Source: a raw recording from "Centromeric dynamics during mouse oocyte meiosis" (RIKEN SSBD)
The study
A collection of confocal time-lapses of mouse oocytes in meiosis, made to follow SUMO, PIAS ligases, Sgo2 (shugoshin 2) and PP2A at centromeres, and centromeric cohesion.

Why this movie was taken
It is one of several recordings of oocytes expressing Sgo2-SunTag. Left panel: fluorescence, with Sgo2-SunTag in green and H2B-mCherry (chromosomes) in magenta, as a maximum projection of 10 planes 2.5 µm apart, so depth is lost and objects at different heights can overlap. Right panel: transmitted light, middle plane only. 0.085 µm per pixel; each panel is about 30 µm wide, so only part of the oocyte is seen. 141 frames, about 2.1 min apart, 0 to 293.9 min; 5 frames are missing and black. The stage at the first frame is not recorded, and no drug or other treatment is stated. Jumps of the whole field are probably the microscope re-centring. Images are smoothed, gamma 0.8, with one fixed contrast per channel; a weak channel can show mostly background, and bleaching is uncorrected, so slow dimming need not be biological.
Question the movie was meant to answer (inferred): where is Sgo2-SunTag relative to the chromosomes, and does its signal or position change over the recording?

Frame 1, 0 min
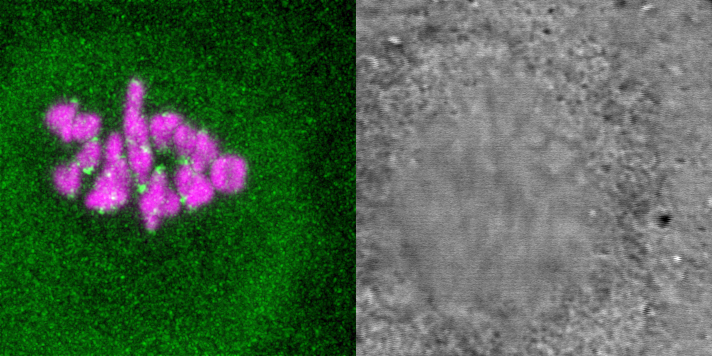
A mouse oocyte in meiosis carries its chromosomes on a spindle that must separate homologues in the first division while keeping sister chromatids paired for the second. From other work, Sgo2 makes this possible by bringing PP2A to centromeres, where the phosphatase keeps the cohesin subunit Rec8 dephosphorylated and so resistant to separase; cohesin along the arms is cut and centromeric cohesin survives. Mouse centromeres lie almost at the chromosome ends, so in a bivalent they should sit at the two outward-facing tips. The movie asks whether Sgo2-SunTag stays there as meiosis proceeds.

The chromosomes are already fully condensed, and their thick, elongated and ring-like bodies fit bivalents of meiosis I. They are loosely gathered rather than in a tight plate, so this is probably prometaphase I, though projection could spread a tilted plate. Sgo2-SunTag forms small foci, many at chromosome tips and edges, as expected for centromeres; foci overlying chromatin cannot be placed in depth. The diffuse signal through the cytoplasm probably includes unbound reporter. In transmitted light, granular organelles are excluded from a smooth, faintly streaked region around the chromosomes, probably the forming spindle, although microtubules are unlabelled.

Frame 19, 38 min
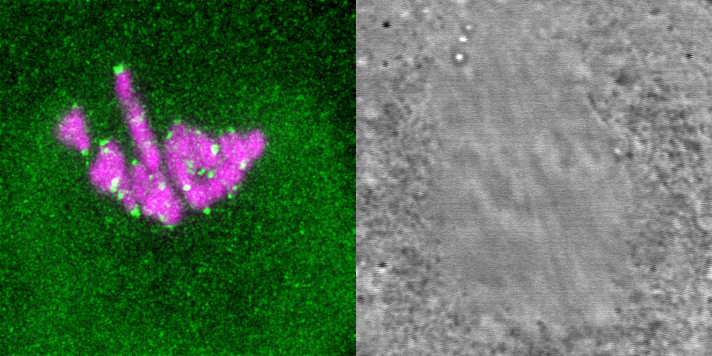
The oocyte is still aligning its bivalents and now looks like late prometaphase I. Until about 25 min the chromosomes stay mostly separate and shuffle locally. By 31 min most have drawn together, and at 38 min they form a dense, curved band, with one small body still apart at its edge. This fits kinetochore microtubules and motors moving bivalents toward the equator, although rotation of a tilted plate could add to the apparent compaction.

The long bivalent becomes thinner and lies parallel to the streaks in the organelle-free zone, which are probably spindle fibres. An Sgo2-SunTag focus sits at its outer tip from the first minutes, already bright at 8-15 min, and is seen again at 25-38 min, as expected for a near-terminal centromere pulled poleward. It dims and brightens between successive time points, which probably reflects the centromere passing between widely spaced optical planes more than Sgo2 leaving and returning. Part of the bivalent's apparent lengthening may be reorientation.

Sgo2 foci elsewhere keep roughly the same number and brightness, about 20-30 bright ones at a time, while the chromosomes gather. Sgo2 was therefore already loaded, and alignment brings no clear further recruitment. No homologues have separated.

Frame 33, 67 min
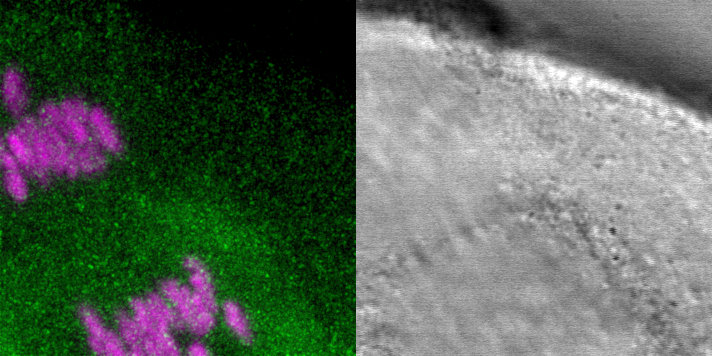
The oocyte has entered anaphase I. Up to 57 min its bivalents still span the equator, with several drawn thin parallel to the probable spindle fibres and Sgo2-SunTag foci at their outer tips, as expected under bipolar tension. At 61 min several bivalents are stretched out or just parting, by 63 min the chromosomes form two facing sets, and by 67 min the distance between the centres of the sets has grown from roughly 9 to 18 µm. This near-synchronous split fits APC/C activation, with separase cutting arm cohesin so that homologues are pulled apart. The outer set lies near the cell surface, where the polar body probably will form.

Sgo2 foci dim steadily as the homologues part. Those at the tips are still bright at 61 min, about ten weaker ones remain at 63 min on both sets, faint ones at 65 min, and by 67 min they cannot be told from the cytoplasmic specks. The cytoplasmic signal persists, so bleaching alone is unlikely; defocus may contribute because H2B also dims, though by much less. In other work, most endogenous Sgo2 leaves pericentromeric chromatin as mouse oocytes exit meiosis I (PMC12436617). Falling activity of the kinases that place Sgo2 there, Mps1 and Bub1 (PMC5612927), could cause this, but neither is measured. The presence of Sgo2 until the split is consistent with protection through separase activation, but neither Rec8 nor sister cohesion is resolved here.

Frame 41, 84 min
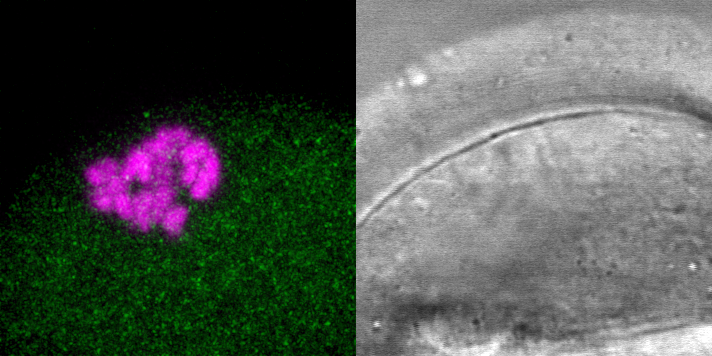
The oocyte is now extruding its first polar body. The two sets of homologues move from about 18 to 23-24 µm apart by 73 min, then stay near that spacing while both remain at least partly in view, so most anaphase elongation is over. A cleft forms at the cell surface between them at about 69-71 min, and from 71 min a boundary extends inward across the probable spindle midzone; by 78 min it spans the whole interface in the middle plane. This fits RhoA-driven actomyosin constriction, though neither is labelled and complete abscission cannot be judged. By 82 min the outer set lies in a domed compartment, confirming that it is the polar body's share; the oocyte's set is out of view after the field shifts.

The polar-body chromosomes round up and clump by 84 min. Their stronger H2B signal may reflect compaction or better focus. Sgo2-SunTag shows only scattered weak specks on them, with no convincing centromeric foci, while diffuse reporter fills the polar body. The oocyte's own set likewise has no foci for as long as it can be seen. Good H2B focus makes defocus a less likely explanation for the loss here.

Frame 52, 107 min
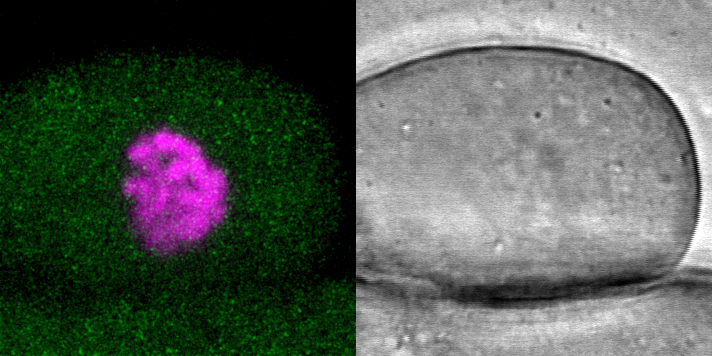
The polar body is rounding up as a separate compartment while its chromosomes leave the outer cortex. By 103 to 107 min its membrane curves steeply down to the oocyte, and a dark band in the diffuse Sgo2-SunTag signal marks the interface between them. This fits advanced cytokinesis, though any remaining midbody connection is not visible.

The chromosomes lie about 1 µm beneath the outer membrane until 92 min, then sit roughly 6 µm inside by 103 min. They go from an open, ring-like cluster to a flat plate about 11 by 5 µm at 92 min, then to a broad, rounded mass. A disc of chromosomes tilting, probably freed as spindle anchorage weakens, explains this better than repeated compaction and expansion. The outlines of individual chromosomes blur, through packing, mild decondensation or defocus.

No Sgo2 foci return on these chromosomes; pale specks over them resemble the cytoplasmic signal. The oocyte's own set remains out of view, so its Sgo2 cannot be judged.

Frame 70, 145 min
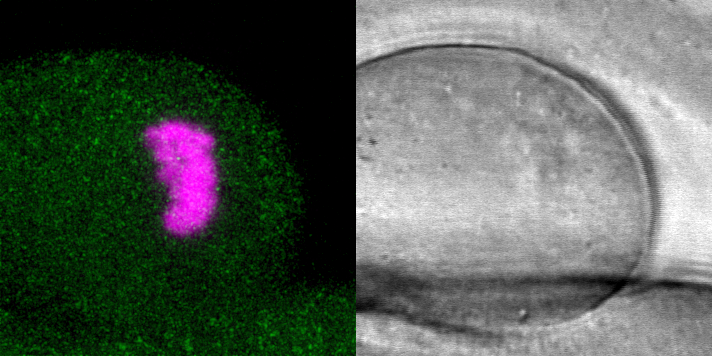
The polar body keeps its chromosomes condensed and turns them into a plate-like arrangement, with no sign of a nucleus forming. The chromatin narrows from a rounded mass about 9 µm across to a curved band about 4 µm thick, while its length stays near 10 µm. Most of this happens by 132 min, and the band then holds its shape. A disc turning edge-on, the motion inferred earlier, explains the constant length and stronger H2B signal best. Some gathering of chromosomes by a metaphase-II-like spindle is also possible, since polar bodies can retain microtubules, but none are labelled here. The dense, sharp-edged band argues against the mild decondensation suggested earlier.

The polar body also becomes rounder, and its lower contour bulges past the contact line, overlapping or indenting the oocyte. Cortical tension after cytokinesis probably drives this, though tilting could contribute.

Sgo2-SunTag still forms no convincing foci along this band, only specks like those in the cytoplasm. The oocyte's own chromosomes remain out of view.

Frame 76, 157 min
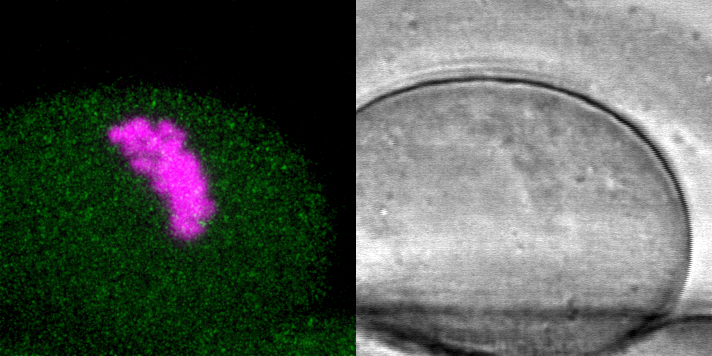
The polar body's chromosomes are turning and moving as a unit inside their cell, still without forming a nucleus. The band's long axis swings by roughly 25-30° while the contact with the oocyte keeps its orientation, so the chromatin is turning rather than the whole cell. Its nearest end also approaches the outer membrane, from about 6 µm to just over 3 µm, mostly between 149 and 155 min. Staying together while turning and shifting suggests mechanical linkage, perhaps through residual spindle microtubules pulled by cortical actin; passive cytoplasmic flow could also do it.

The band lengthens only slightly, from about 10 to 11-12 µm, and by 157 min its outline is more lobed, with chromosome-sized knobs. These may be condensed chromosomes seen from a slightly different angle, and they argue further against decondensation.

Sgo2-SunTag shows no lasting foci. A speck at one end of the band at 157 min is too isolated to count as centromeric recruitment.

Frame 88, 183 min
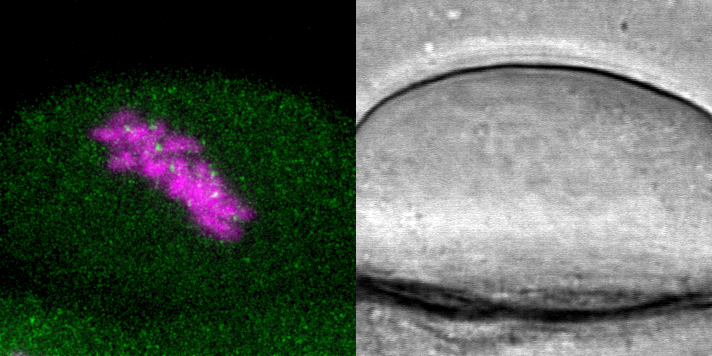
Sgo2 returns to the polar body's chromosomes, the first convincing foci since anaphase I. A few pale Sgo2-SunTag foci appear on the chromatin at about 170 min, become clearer by 178 min, and at 183 min are scattered along much of the band, several of them well above the cytoplasmic specks. The earlier absence was therefore a low phase, not permanent loss. Cdk1 and Bub1 activity rising again as the polar body enters a meiosis-II-like state would explain this, with Sgo2 binding sister centromeres; neither kinase nor the centromeres are labelled, and better focus could contribute.

The chromosomes also spread: the band lengthens from about 12 to 16 µm, its H2B signal becomes dimmer and patchier, and chromosome-like lobes stick out. Its axis turns closer to parallel with the contact. Less overlap in a loosening or tilting plate explains this better than decondensation or separation of sisters, since no two sets form.

The dome keeps its curvature, while the bulge below the contact line shrinks, probably because the cell tilts.

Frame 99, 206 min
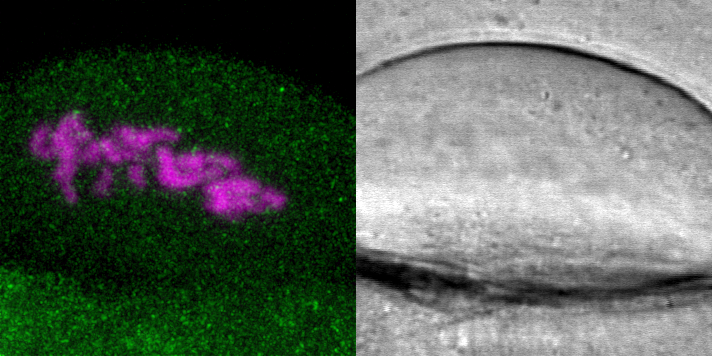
The polar body's chromosomes are losing their tight plate and spreading into a loose row, while still condensed. The chromatin lengthens from about 16 to 21 µm by 197 min, then only to about 22 µm. Gaps open between clumps by 193 min, and by 197 min separate rods point toward the oocyte. The row is now about twice the 10-12 µm seen before 160 min, so tilting of a rigid disc, which I favoured earlier, cannot explain it alone. Probably a weak or disorganised spindle no longer holds the chromosomes together, and cortical or cytoplasmic forces spread them; microtubules are unlabelled. No two opposing sets form, so this is not an orderly anaphase II.

Sgo2-SunTag foci stay on the chromatin through about 202 min, then weaken, leaving only a few faint ones at 206 min although H2B still resolves single rods. Falling kinase activity or Sgo2 turnover could lower centromeric Sgo2. Bleaching is a weaker explanation, because the diffuse reporter in the polar body hardly changes; chromosomes spreading between optical planes could hide some foci. Chromatin appears briefly inside the oocyte at 191 min, but too little to judge its Sgo2.

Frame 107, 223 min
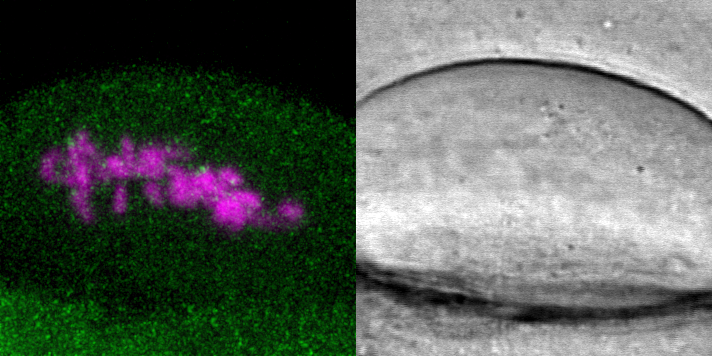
The polar body now holds its chromosomes in a stable, spread-out arrangement. The row stays at about 22 µm, so the spreading seen before 200 min has essentially stopped, and the rods facing the oocyte keep nearly the same places and lengths. Such limited movement suggests that the chromosomes are tethered, perhaps by remaining microtubules, or that forces in the cytoplasm are now weak. The main change is that the chromatin at one end becomes a separate round body by 212 min, joined to the rest by only a faint strand, and then stays there. Short rods also become clear on the outer side, but no two sets move apart, and the chromatin remains condensed without forming a nucleus.

Weak Sgo2-SunTag foci remain on the chromatin. At 214-223 min several recur at the same sites, many along the outer edge, more often than cytoplasmic specks would by chance, although each is close to noise in a single time point. Some Sgo2 therefore still binds these chromosomes, probably at sister centromeres, at a lower level than around 183 min.

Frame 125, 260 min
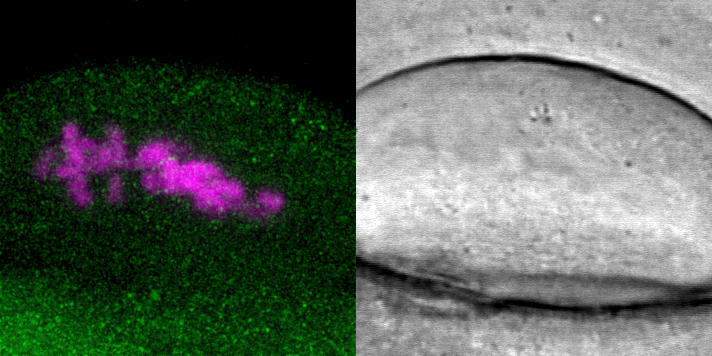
The polar body is holding its condensed chromosomes in a slowly settling arrangement. Over these 37 minutes the row shortens slightly, from about 22.5 to 21 µm, and the chromatin regroups: the middle clumps merge with the dense mass, while a gap opens between that mass and the crossed rods at one end, clear by about 250 min and bridged by a faint strand. The round body at the other end stays joined in the same way. Small movements in depth could add to this, but the gap lasts. Persistent condensation without a nucleus or two separating sets fits a metaphase-II-like stall, with Cdk1 probably still active and sister cohesion holding, though neither is measured. Residual microtubules or entanglement could tether the chromosomes and draw neighbouring ones together.

The weak Sgo2-SunTag foci fade after about 227 min. Later specks on the chromatin are no commoner than in the cytoplasm, and at 260 min almost none stand out. The diffuse reporter in the polar body falls only slightly, so bleaching alone does not easily explain the loss; Sgo2 leaving the centromeres, or chromosomes lying between optical planes, could. Without the oocyte's own chromosomes, the polar body cannot tell us whether Sgo2 remains on them.

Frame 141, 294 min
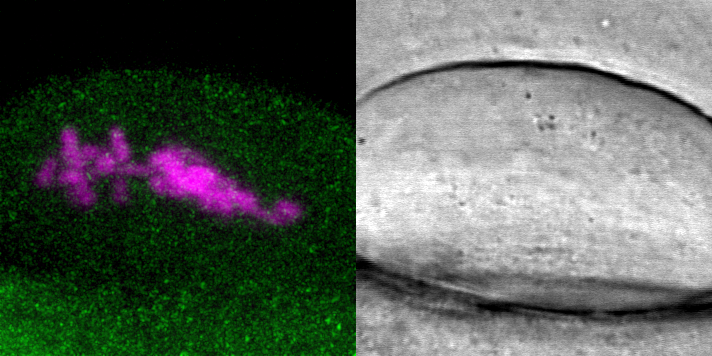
The polar body still holds condensed chromosomes in a stalled, meiosis-II-like state, and its row of chromatin loosens only slightly. The row lengthens from about 21 to 22 µm, mostly after 277 min. The crossed rods at one end keep their spacing, while the gap between them and the dense mass widens by roughly 0.3-0.5 µm and remains bridged by faint chromatin. The round body at the other end also moves slightly farther away. Weak forces stretching chromosomes that remain tethered or entangled could explain this, though a small tilt could too. No nucleus forms and no two sets separate, but sister cohesion is not resolved.

Pale Sgo2-SunTag specks appear on one end of the dense mass in several frames, close to cytoplasmic noise, so low residual binding remains possible but unproven. Overall, Sgo2 marks bivalent tips before anaphase I, falls sharply at that transition, returns to the polar body's chromosomes from about 165-170 min, weakens after about 202 min and is lost in noise after about 227 min. Its later behaviour on the oocyte's own chromosomes is not shown here.

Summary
In meiosis I the oocyte separates homologues but keeps sister chromatids paired. From other work, Sgo2 brings PP2A to centromeres, protecting Rec8 there from separase. At 0 min the bivalents were condensed but loosely gathered, with Sgo2-SunTag foci at many tips and edges. They had formed a band by 38 min and showed signs of bipolar tension by 57 min, with foci of steady number and brightness. Homologues split between 57 and 63 min, and Sgo2 foci dimmed with them and were gone by 67 min, probably as kinase activity fell. The outer set was extruded into the first polar body, with a cleft from about 70 min and a dome by 82 min. From then on the movie follows almost only the polar body. Its chromosomes turned and moved as a compact plate until about 157 min, regained weak Sgo2 foci from about 165-170 min, and spread into a row by about 200 min. The foci weakened after about 202 min and could not be followed after about 227 min. The chromosomes stayed condensed to 294 min, without a nucleus or an orderly second division, probably in a stalled meiosis-II-like state.

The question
Largely answered for meiosis I, partly for afterwards. Before anaphase I, Sgo2-SunTag lies on chromosomes as small foci, most convincingly at the poleward tips of stretched bivalents (from the first minutes to 61 min), as expected for centromeres. Its foci dim over about 6-8 min as homologues part (61-67 min) and are absent or unconvincing at 67-157 min, although the diffuse reporter persists. They return on the polar body's chromosomes at about 165-170 min, are strongest near 175-195 min, still recur at fixed sites at 214-223 min, and then fall to the level of cytoplasmic noise. Exact centromere placement is not shown, without a kinetochore marker and with depth lost, and neither is the oocyte's own Sgo2 in meiosis II in this movie. In the three companion recordings, the oocyte's chromosomes also lose their foci at anaphase I and regain them about 85-90 min later. This agrees with endogenous Sgo2 leaving at meiosis I exit and being recruited again toward metaphase II (PMC12436617).

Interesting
1. Sgo2 foci reappear in the polar body about 105 min after anaphase onset, somewhat later than on the oocyte's chromosomes in the companion recordings. The polar body may re-enter an M-phase-like state and rebuild the Sgo2 site, which in oocyte meiosis I depends on both Mps1 and Bub1 (PMC5612927). The return is fairly certain, because foci recur at fixed sites and the chromosomes were already in focus before it; the cause and the delay are not. One companion polar body regains strong foci while another shows almost none, so the level varies. Test: add a kinetochore marker, image both chromosome sets, and inhibit Mps1, Bub1 or Cdk1.

2. The compact chromatin roughly doubles in length between about 160 and 200 min, then barely moves, while staying condensed. A failing spindle may release chromosomes that remain tethered or entangled. The oocyte's own chromosomes also scatter around the time Sgo2 returns in the companion recordings, so the cause may lie in entry into meiosis II and need not be peculiar to the polar body. The spreading is fairly certain, the cause is not. Test: image microtubules and actin, depolymerise each, and count chromatids in spreads to check sister cohesion.

3. The diffuse reporter is dimmer in the polar body than in the adjoining oocyte, about half as bright at 206-294 min. The oocyte's outer region was already about half as bright as the region deeper inside just before division, so cell thickness or uneven distribution may explain much of this, rather than less synthesis or more degradation. A companion polar body with dim diffuse reporter still has bright foci, so a low diffuse level need not limit centromeric Sgo2. Low confidence on the cause. Test: measure single-plane intensity against an inert fluorescent protein, and block translation or the proteasome.

